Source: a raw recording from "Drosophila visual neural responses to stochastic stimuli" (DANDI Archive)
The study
The authors altered ion channel expression in single cell types of the fly motion-detection circuit and asked how input timing sets speed tuning. T4 (light edges) and T5 (dark edges) are direction-selective; T4 receives excitation from Mi1 and Tm3 and inhibition from Mi4 and CT1.

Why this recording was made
By its label it is a genetic control, with the Mi1 driver but no manipulation, for comparison with manipulated flies. Two-photon imaging (930 nm) of the optic lobe of a living female fly; GCaMP6f in T4 and T5 brightens as calcium rises. Left: fluorescence, fixed contrast. Right: dF/F against each pixel's 25th percentile in this clip, -100% (black) to +526.6% (white). The session included isolated bars, but stimuli and their times in this clip are not stored. Raw frames 1-780 of 12762, 4 averaged per frame (about 0.31 s), 0-59.69 s, assuming 13 Hz (a header says 3 Hz, taken as an error). Scale not recorded; view may be rotated or mirrored. Frames appear already motion-corrected: 201 raw frames were shifted over 8 px, so black margins, jumps and edge signals can be artefacts. Stripes or uniform flicker are probably stray stimulus light. No structures are labelled. The clip was not chosen for its content and may be uneventful.

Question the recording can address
Does T4/T5 fluorescence change during this minute, and if so where and when, apart from movement and stray light?

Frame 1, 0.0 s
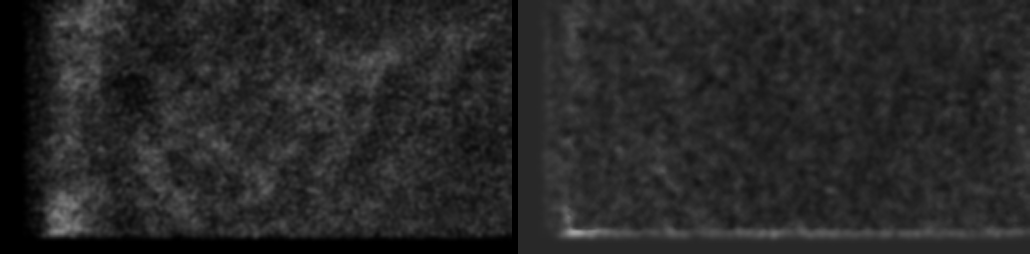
T4 and T5 neurons compute motion direction for each point in the fly's view. In general, T4 dendrites sample light-edge signals in the medulla and T5 dendrites sample dark-edge signals in the lobula, and both send axons to four lobula plate layers, each tuned to one direction. A T4 cell compares inputs that differ in position and timing: Mi1 and Tm3 excite it, while Mi4 and CT1 inhibit it, so motion in the preferred direction depolarizes it and opens calcium channels. GCaMP6f reports that calcium, lagging the voltage by tenths of a second. The study alters channels in single input types to ask whether input timing sets speed tuning; this fly carries the Mi1 driver alone, so its Mi1 cells should keep normal timing.

At the start the T4/T5 population appears near its resting calcium level. The neurites give dim, mottled fluorescence, with a brighter band along one side and faint oblique strands that may be neuropil or axon bundles, though no layer can be identified. Relative to baseline, the tissue is almost uniform and grainy, and the enlarged region shows only noise-sized spots, with no cluster of active terminals. The bright line at the tissue margin follows the motion-correction border, so it is not evidence of calcium entry.

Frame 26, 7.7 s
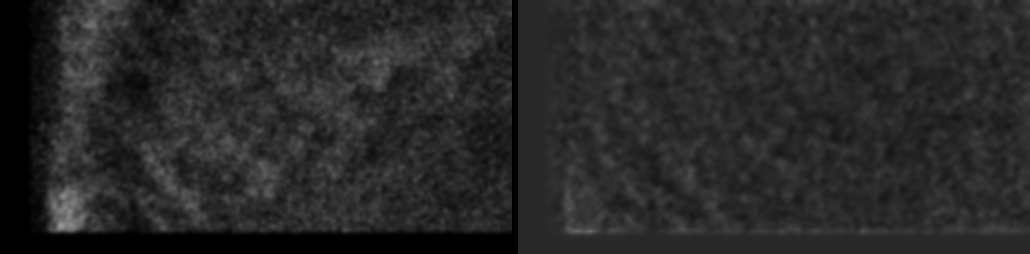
A small group of neighbouring T4/T5 neurites probably has a brief calcium rise at 3.7 s. A short oblique row in mid-tissue, brightest at its two ends, about doubles in fluorescence within 0.3 s and loses over half of that gain in the next 0.3 s, returning to the weak level it showed earlier. That is what brief opening of calcium channels, followed by calcium clearance and release from GCaMP6f, would give. The surrounding strands keep their place and brightness, which argues against tissue movement or stray light.

T4/T5 are arranged retinotopically, so a moving edge crossing a small patch of the visual field could do this. However, four of five other flies filmed under the same type of session stay quiet at this moment, so spontaneous activity is at least as likely. The weaker streaks at 1.2 s coincide with a small rise in three of those flies and may be a weak visual response. The brain shifts at 5.2 s, as the missing margin shows, yet nothing lights up, so displacement alone need not raise the signal. By 7.7 s the population is back near baseline.

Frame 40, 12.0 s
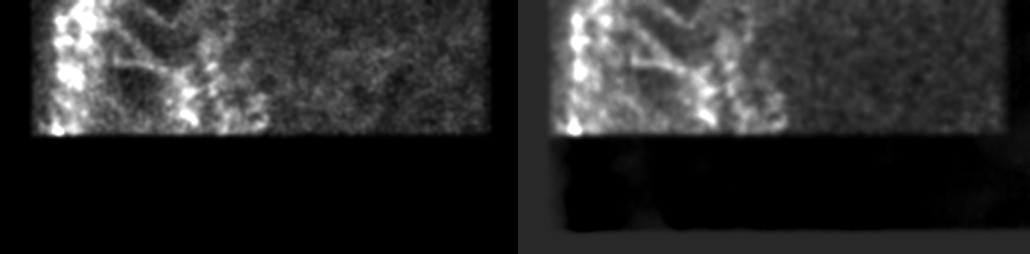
T4/T5 neurites along the marginal band, and in a beaded cluster joined to it by branching strands, have a strong calcium rise by 12.0 s that is probably a visual response. The band becomes three to four times brighter, most of it within about 0.6 s, as expected when calcium channels open together in many neighbouring cells. Other flies from similar sessions light up at the same moment, including two that needed no large motion correction, so a shared stimulus explains the timing better than chance movement. The brain did move as well, because this frame needed a very large correction, but the strands already visible at 10.5 and 11.4 s keep their places through it. The far half of the tissue stays dim, arguing against stray light, and the black zone is missing data.

A weaker response comes first. From about 9.5 s a compact patch on the far side brightens, is widest at 10.2 s together with a thin line beyond it and strands beside the marginal band, and is gone by 11.4 s. Four of five other flies also brighten from about 9 s, so this too is probably evoked, in a limited set of cells.

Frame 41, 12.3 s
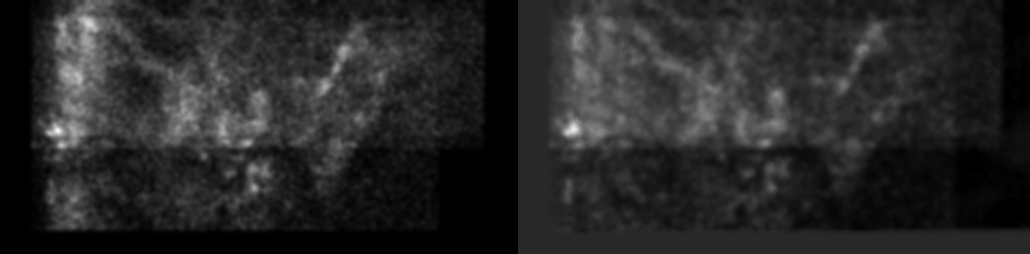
The calcium response is starting to travel across the T4/T5 population, away from the marginal band. By 12.3 s the band and beaded cluster have lost much of their brightness, except for one spot low in the band, while an oblique strand lights up on the far side. A moving edge or bar would do this, because T4/T5 map neighbouring points of the visual field onto neighbouring terminals: calcium falls where the edge has passed and rises where it arrives. In two other flies that needed no large motion correction, activity passes outward in the same way at the same time, and active neurites lose up to half of their signal in 0.3 s. So large a drop therefore does not require the neurites to leave focus.

Brain movement still distorts this frame. Raw frames with different shifts were averaged, which makes the sharp step across the tissue and the dimmer strip beyond it, so the strip does not show lower calcium, and some blurring of the thin strands is artificial.

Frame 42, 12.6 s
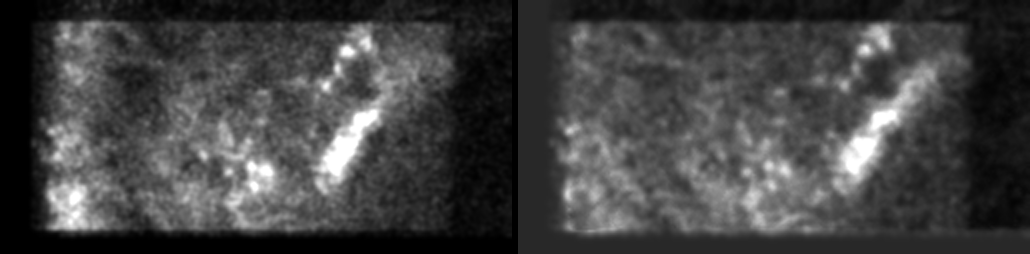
The travelling calcium response reaches the oblique bundle, where a group of neighbouring T4/T5 neurites becomes the brightest structure in view within about 0.3 s. It forms a thick oblique segment, strong in raw fluorescence and dF/F, beside the beaded strand that lit up at 12.3 s, while the marginal band keeps only part of its signal. This is the order expected if an edge or bar is moving over successive columns and calcium channels open in each group in turn. GCaMP6f in fly neurites can rise this fast, and flies that needed no large motion correction show equally sudden local onsets at this stage.

A change of depth is unlikely to be the main cause. The tissue beside the marginal band again matches its resting pattern closely, so the focal plane there has hardly changed. Only faint, curved traces lay near this site at 12.3 s, in the strip dimmed by averaging, so some of the increase is artificial. That dimming affected the whole strip, though, and cannot explain why this segment far outshines its neighbours. Stray light would not be so local.

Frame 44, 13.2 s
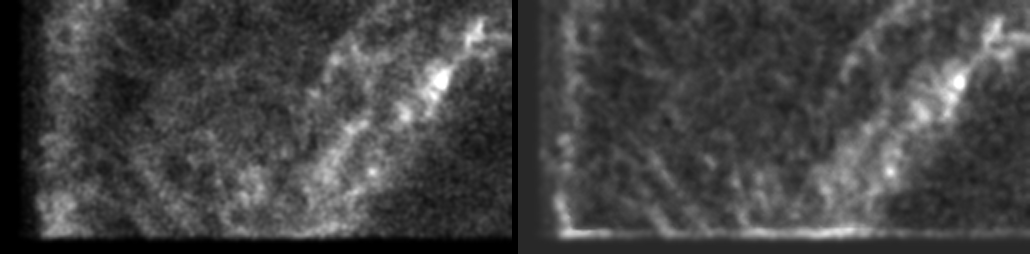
The calcium response runs on along the oblique band of T4/T5 neurites toward the far side. By 12.9 s the solid segment has given way to a long beaded band, and by 13.2 s its inner part is much dimmer while a spot farther out stays bright and fine branches light up beyond it. Since 12.0 s the centre of activity has crossed more than half of the imaged tissue, as a retinotopic sweep of calcium entry behind a moving edge or bar would do. Other flies show the same outward sweep in the same second.

The changing outline fits different neurites becoming active as the stimulus passes. Tissue near the marginal band keeps its resting pattern, so a shift of depth is not needed, although some movement continues and may contribute to the sharpness of thin strands. Part of the far stretch lay in the missing or dimmed strip at 12.6 s, so its exact onset is unknown. The bright line along the tissue edge is a correction artefact.

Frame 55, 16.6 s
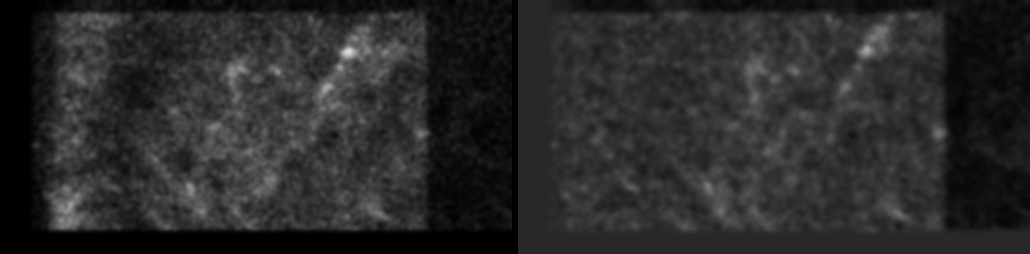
The sweep of activity has left the T4/T5 neurites in view: the bright oblique band becomes a diffuse haze by 13.8 s and is mostly gone by 14.5 s. Calcium clearance and GCaMP6f release can account for this, since neurites in other flies dim at a similar rate once the same response passes. Loss of focus could add to the blurring of beads and branches.

From 13.8 to 16.6 s a mid-tissue strand and the marginal band stay nearly in place at modest brightness, so most labelled neurites are probably returning to resting calcium. Two small groups on the far side brighten slightly around 15.4 s and look more branched by 16.0 s; they could be weakly active terminals or neurites drifting slightly in depth. Their later course is unknown, because that side is missing data at 16.6 s. That large brain shift brings only sharper beads in the mid-tissue strand and no surge, which shows that movement of this size does not by itself light up the population.

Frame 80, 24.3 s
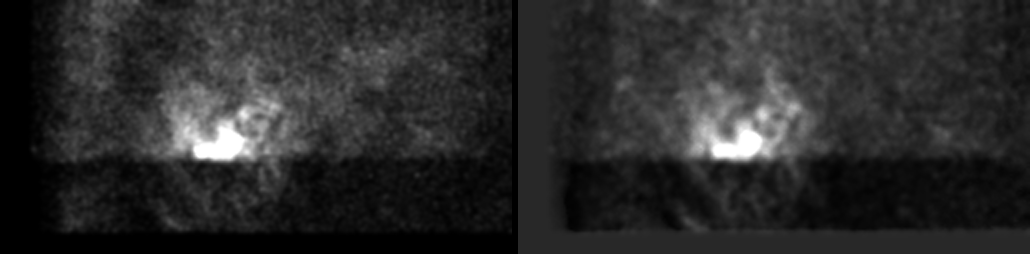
A new strong calcium response begins in the T4/T5 population at about 24 s. Strands and a lacy tangle between the marginal band and mid-tissue light up by 24.0 s, before the large brain shift, and at 24.3 s a tight cluster there exceeds the top of the dF/F scale. Activity begins near 24 s in other flies too, so a shared visual stimulus is the likely cause. The straight cut through the cluster comes from averaging differently shifted raw frames, and its dark holes may be gaps between tangled neurites. The marginal band stays dim, unlike at 12.0 s, which also argues against stray light.

Before this, most cells were probably near resting calcium. A row of beads in mid-tissue brightens briefly at 18.2 s without changing place and fades by 20.3 s, as a few active terminals might, though a depth drift cannot be excluded. Neurites around a dark gap on the far side, visible at 16.0 and 17.8 s, return from 21.8 s, are clear at 22.5-23.4 s and fade by 23.7 s. They lie at the same place each time, so they are the same structures, either repeatedly active or repeatedly in focus.

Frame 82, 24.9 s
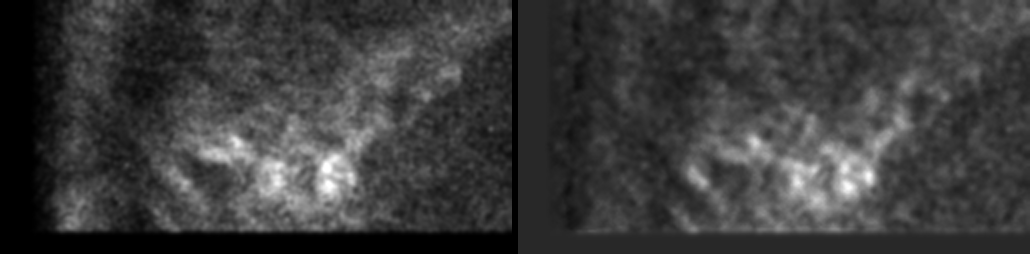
The calcium response spreads through a branching network of T4/T5 neurites at 24.6 s and moves outward, away from the marginal band, by 24.9 s. Straight strands cross between bright beads at 24.6 s, and the fine branching makes the lacy rings of the previous moment more likely tangled neurites than cell bodies. By 24.9 s the first cluster has dimmed and the brightest spots lie at the base of an oblique band running toward the far side.

This progression resembles the sweep at 12-13 s, and in other flies activity also moves outward at this time, so a moving edge or bar exciting retinotopic neighbours in turn is the likely cause. Much of the network's signal goes within about 0.3 s, which is fast, but active neurites in flies that needed no large motion correction can dim as quickly. The brain is also moving, so part of the change in outline may come from depth, and some of the apparent spread by 24.6 s is only recovery of the artificially dimmed strip. The marginal band remains modest.

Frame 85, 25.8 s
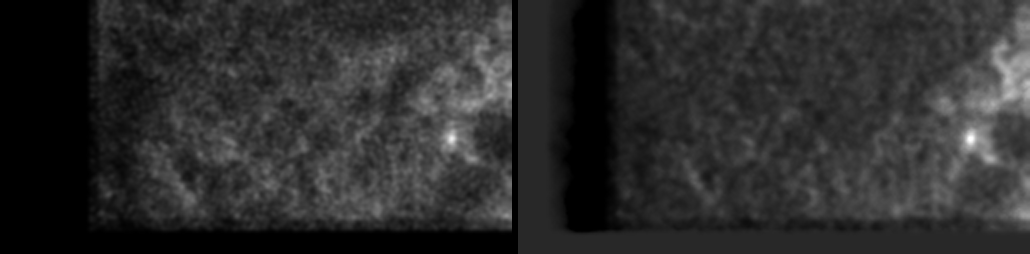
The calcium response continues outward along the oblique band of T4/T5 neurites and reaches the far side in under a second, while the tangle at its base fades by 25.5 s. A slender continuous band at 25.2 s gives way to an arc with a far patch at 25.5 s and to crooked branches around dark gaps at 25.8 s. Successive groups of retinotopic neighbours lighting up behind a moving edge would change the outline in this way, and other flies show an outward sweep of matching timing. Since 24.0 s the activity has crossed more than half of the tissue.

The brain is displaced sideways at 25.8 s, which removes the marginal band from view, but the mid-tissue still matches its resting pattern, so its depth has changed little. A compact spot below the arc, faint at 25.5 s and much brighter in nearly the same place at 25.8 s, is probably an active terminal, although a densely labelled neurite coming into focus would look similar. The gaps may be unlabelled tissue such as cell bodies or tracheae.

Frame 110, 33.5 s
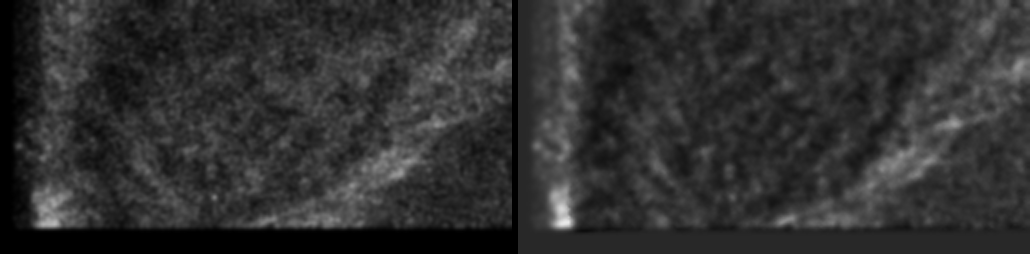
The T4/T5 population returns toward resting calcium once the outward response has passed, and a new response begins on the far side by 33.5 s. The compact spot is last clear at 26.2 s and gone by 27.1 s, with the branches around it fading over the same second, as calcium clearance would produce, although the brain also returns to its usual position. From about 27 to 32 s the marginal band and faint oblique strands change little, despite small shifts of the brain near 28-29 s.

A long oblique bundle of fine parallel strands then brightens from about 33.2 s in both raw fluorescence and dF/F. In other flies, including two that needed no large motion correction, activity starts on the far side at almost the same time, so calcium entry evoked by a shared stimulus is the likely cause. The tissue near the marginal band keeps its resting pattern apart from a slight sideways drift, so little change of depth is needed. The high dF/F at the correction margin may be inflated by a low baseline.

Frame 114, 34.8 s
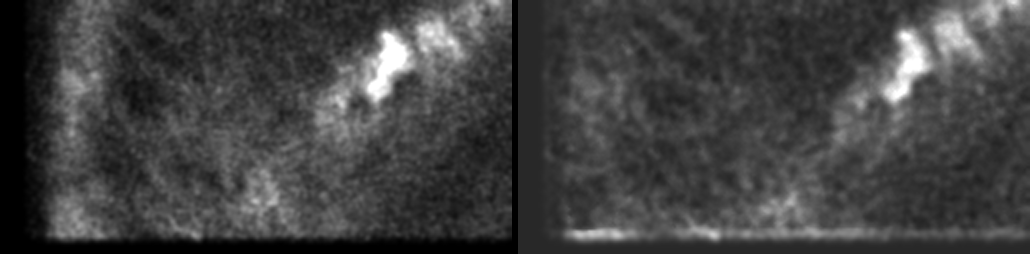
The calcium response runs inward along the oblique bundle of T4/T5 neurites, the reverse of the sweeps at 12-13 s and 24-26 s. The parallel strands blur at 33.8 s, beads light up at the bundle's far end by 34.2 s, a round spot beside a loop around a dark gap follows at 34.5 s, and by 34.8 s a thick, crooked segment nearer mid-tissue is brightest while the spot has dimmed to a blocky patch. An edge or bar moving the opposite way would excite retinotopic neighbours in this order. Other flies show an inward sweep at this stage too, so the direction is set by something they share, most simply the stimulus.

The bundle's outline changes because different neurites become active. The tissue near the marginal band keeps most of its resting pattern, so a depth shift is not needed, though the retreating correction margin shows that the brain is moving somewhat. The marginal band changes only modestly, arguing against stray light; the bright line along the lower tissue edge is a correction artefact.

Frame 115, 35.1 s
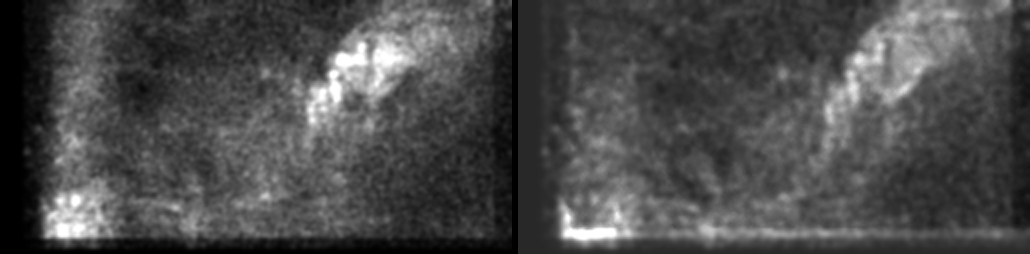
The calcium response moves still farther inward along the oblique bundle. Within about 0.3 s the thick, crooked segment of T4/T5 neurites is replaced by a row of separate beads and a fan of finer neurites split by a narrow dark gap, while the blocky patch beyond it fades to haze. This is what a moving edge would leave behind: the outer terminals clear their calcium as the next group inward takes it up. A weaker patch already lay close to the innermost beads at 34.8 s, so these terminals were probably starting to respond. Some shift of depth may still sharpen or blur the outlines.

At the same time beads appear at the lower end of the marginal band, far from the bundle. Two distant groups of T4/T5 cells, or two compartments of the same cells, can respond to one stimulus, and other flies also light up at the corresponding corner in this phase. The saturated dF/F along that corner's edge is nevertheless partly a correction artefact.

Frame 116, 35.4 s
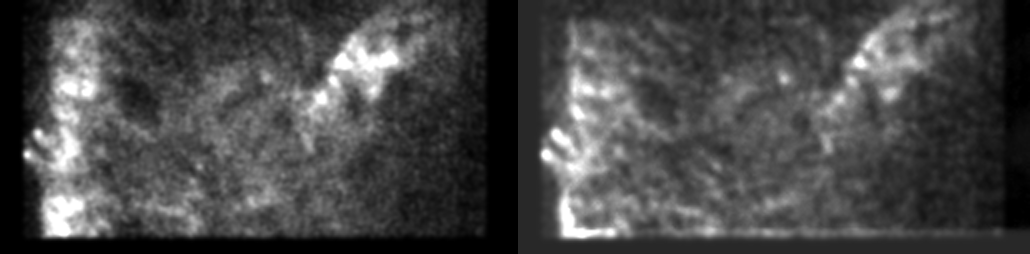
T4/T5 neurites along the whole marginal band light up within about 0.3 s as the inward response passes, and beads and two short finger-like processes stand out at the band's outer edge. The band reaches roughly three times its resting brightness, probably through calcium entry in many neighbouring neurites. It took part in the response at 12.0 s but not in the one at 24-25 s, and other flies also have a marginal region that responds on the first occasion, and again around this time, but not near 24 s. The stimuli therefore probably differ, perhaps in contrast polarity, and the band may hold a compartment that responds to only one kind; that is a guess.

Movement may add to the effect. Faint spots already lay close to both fingertips at 35.1 s, so the fingers may have brightened in place, but averaging could also have mixed in a new depth, and their dF/F is probably inflated by a low baseline at the often-missing margin. In the oblique bundle the fan contracts into a blocky patch and its innermost beads dim, as falling calcium would allow. The dim far side argues against stray light.

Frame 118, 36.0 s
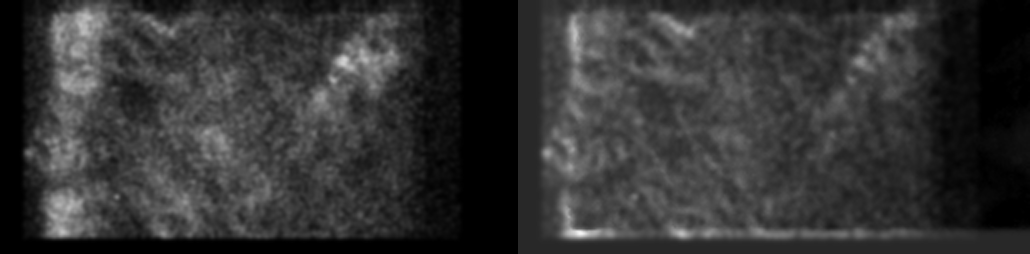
T4/T5 neurites in the marginal band and the oblique bundle dim together over about 0.6 s as the response ends. The bundle keeps its forked outline and the fingers stay in place while they weaken, so falling calcium, through clearance and GCaMP6f release, is the simplest explanation. In two other flies that needed no large motion correction the response has largely faded by this time as well.

Focus drift may contribute: the band's separate beads give way to a smoother outline by 36.0 s, its upper part brightens at 35.7 s while its middle dims, and fine oblique strands appear beside it and persist. The brightening of the upper band could also be the last part of the response to arrive. The missing far side at 35.7 s cannot explain the bundle's fade, because its inner beads lie well inside the imaged tissue.

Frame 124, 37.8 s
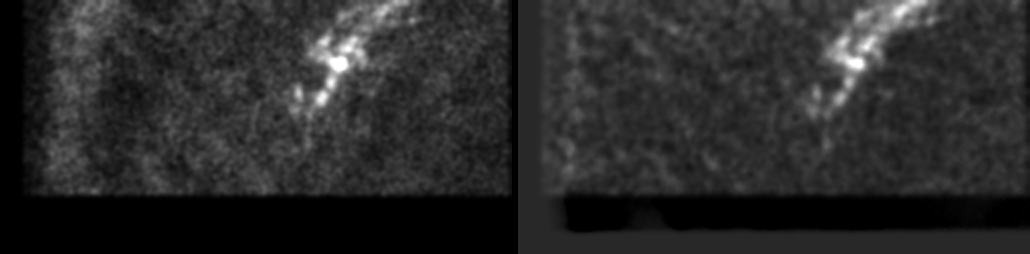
The forked bundle of T4/T5 neurites fades to haze by 36.6 s, as falling calcium would allow, and then a row of beads brightens at a fixed place over about 0.9 s. A smooth arc emerges at 36.9 s, resolves into parallel strands and beads by 37.2 s and strengthens to 37.8 s. The row resembles the beads seen in mid-tissue at 18.2 s, at nearly the same site, so these are probably the same neurites. Their signal does not travel, unlike the earlier sweeps, and the two flies that needed no large motion correction are quiet at this time.

Two causes remain open. The missing margin moves from the far side to the lower edge as the arc appears, so the brain was shifting and may have brought the row into focus. The correction margin is almost steady from 37.5 s, however, and the brightest bead strengthens in nearly the same place, so sustained calcium entry into a few terminals is also plausible. The marginal band stays dim and loses its bright patches, arguing against stray light; its lowest part is now missing data.

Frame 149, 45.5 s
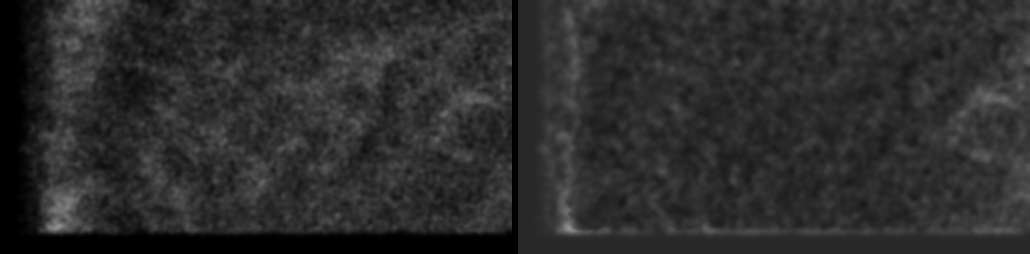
The beaded T4/T5 neurites of the oblique bundle stay bright at a fixed place for about 3 s, then dim at 41.2-41.5 s. From 37.8 to 40.9 s the same beads keep their order and nearly their positions. They fade while still recognisable and while the brain remains displaced, since the correction margin does not retreat until about 42.5 s. A simple return of the brain to its usual position therefore does not explain the loss, and falling calcium in a few terminals becomes more plausible, although a slow change of depth could look the same. The outer bundle dims by 39.1 s, before the beads do.

Slight haze at the same site at 44.3 s suggests that the neurites remain near the plane at low signal, and most T4/T5 cells are then probably near resting calcium. At 45.5 s a faint loop of neurites appears around a dark gap on the far side, close to the gap seen at 22-23 s. Activity begins on the far side in other flies at about this time, so this may be the first sign of a response.

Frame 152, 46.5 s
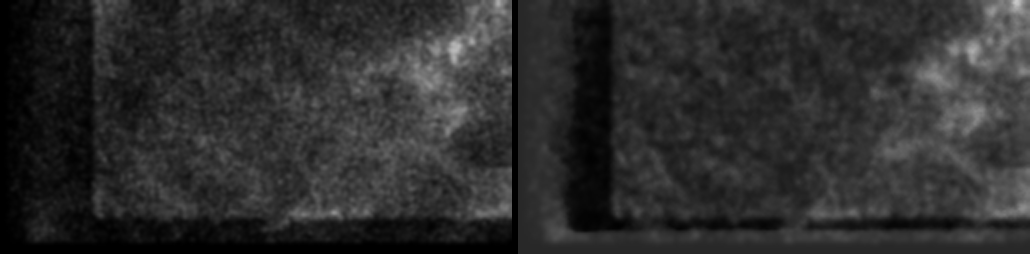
A calcium response begins in T4/T5 neurites on the far side of the tissue, around the dark gap, and brightens over about 0.6 s. From 45.5 to 46.2 s the rim facing mid-tissue stays in nearly the same place as it strengthens in raw fluorescence and dF/F, changing from a soft patch to a thin, crooked segment with a side branch. Other flies, including two that needed no large motion correction, become active on the same side at this time, so a shared stimulus opening calcium channels is the likely cause.

The brain moves too: a large sideways correction removes the marginal band from view, so its calcium level is unknown. By 46.5 s broad, hazy patches along the oblique bundle replace the segment. Some of that haze is probably blur from averaging differently shifted raw frames, but the response moving on to neighbouring neurites would also redistribute the signal. Mid-tissue stays dim, arguing against stray light.

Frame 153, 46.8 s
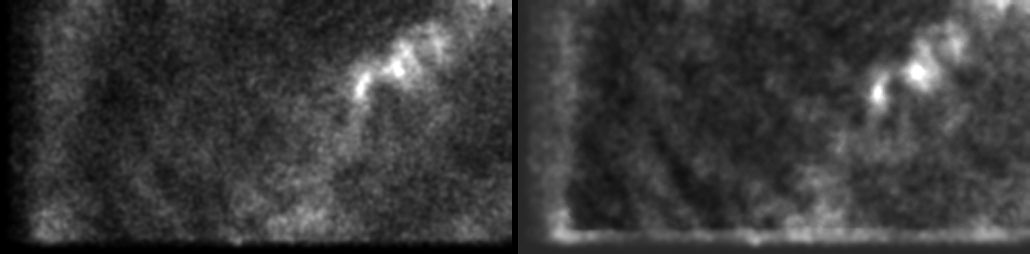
The calcium response moves inward onto the oblique bundle, where T4/T5 neurites brighten sharply within about 0.3 s. The broad haze of 46.5 s gives way to a row of compact, crooked beads linked by thinner neurites, strong in raw fluorescence and dF/F, and the innermost bead lies where almost no signal stood out before. This repeats the inward direction of 34-35 s, and other flies show an inward sweep during these seconds, so an edge or bar moving over successive columns is the likely stimulus.

The missing-data margin retreats at the same moment, so part of the sharper focus comes from the brain settling back and from less blur by averaging. That would not explain why the brightest neurites lie closer to mid-tissue than before. The marginal band returns to view at only modest brightness, so its T4/T5 neurites show no strong response, and stray light is unlikely. The bright lower edge is a correction artefact.

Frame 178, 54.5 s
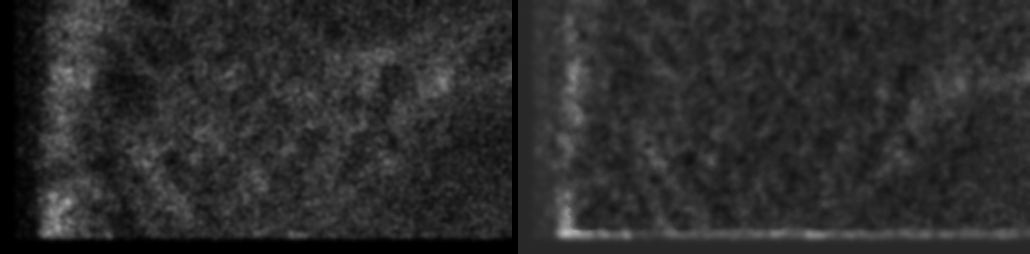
The calcium response sweeps on inward across the T4/T5 population before dying away. At 47.1 s a long chain of beads lights up along the oblique bundle, at 47.4 s its inner end reaches mid-tissue, and by 47.7 s the brightest spots and a pair of parallel strands lie close to the marginal band. Since 46.2 s the activity has crossed about half of the tissue, with other flies showing a comparable sweep, so a moving edge or bar is the likely cause. The marginal band itself does not join in. The first part of this advance occurs with the whole field in view; the large shift at 47.7-48.0 s comes later and cannot have produced it.

By 48.3 s the mid-tissue spots are weak, and the parallel strands stay in place while fading over several seconds, as slowly falling calcium could allow. A dim row of beads with spacing much like that of 46.8 s is present at 50.5 s, probably the same neurites at lower calcium, though partial focus could look the same. By 52.0-54.5 s only thin strands, isolated spots and a slightly patchier marginal band remain, near resting brightness.

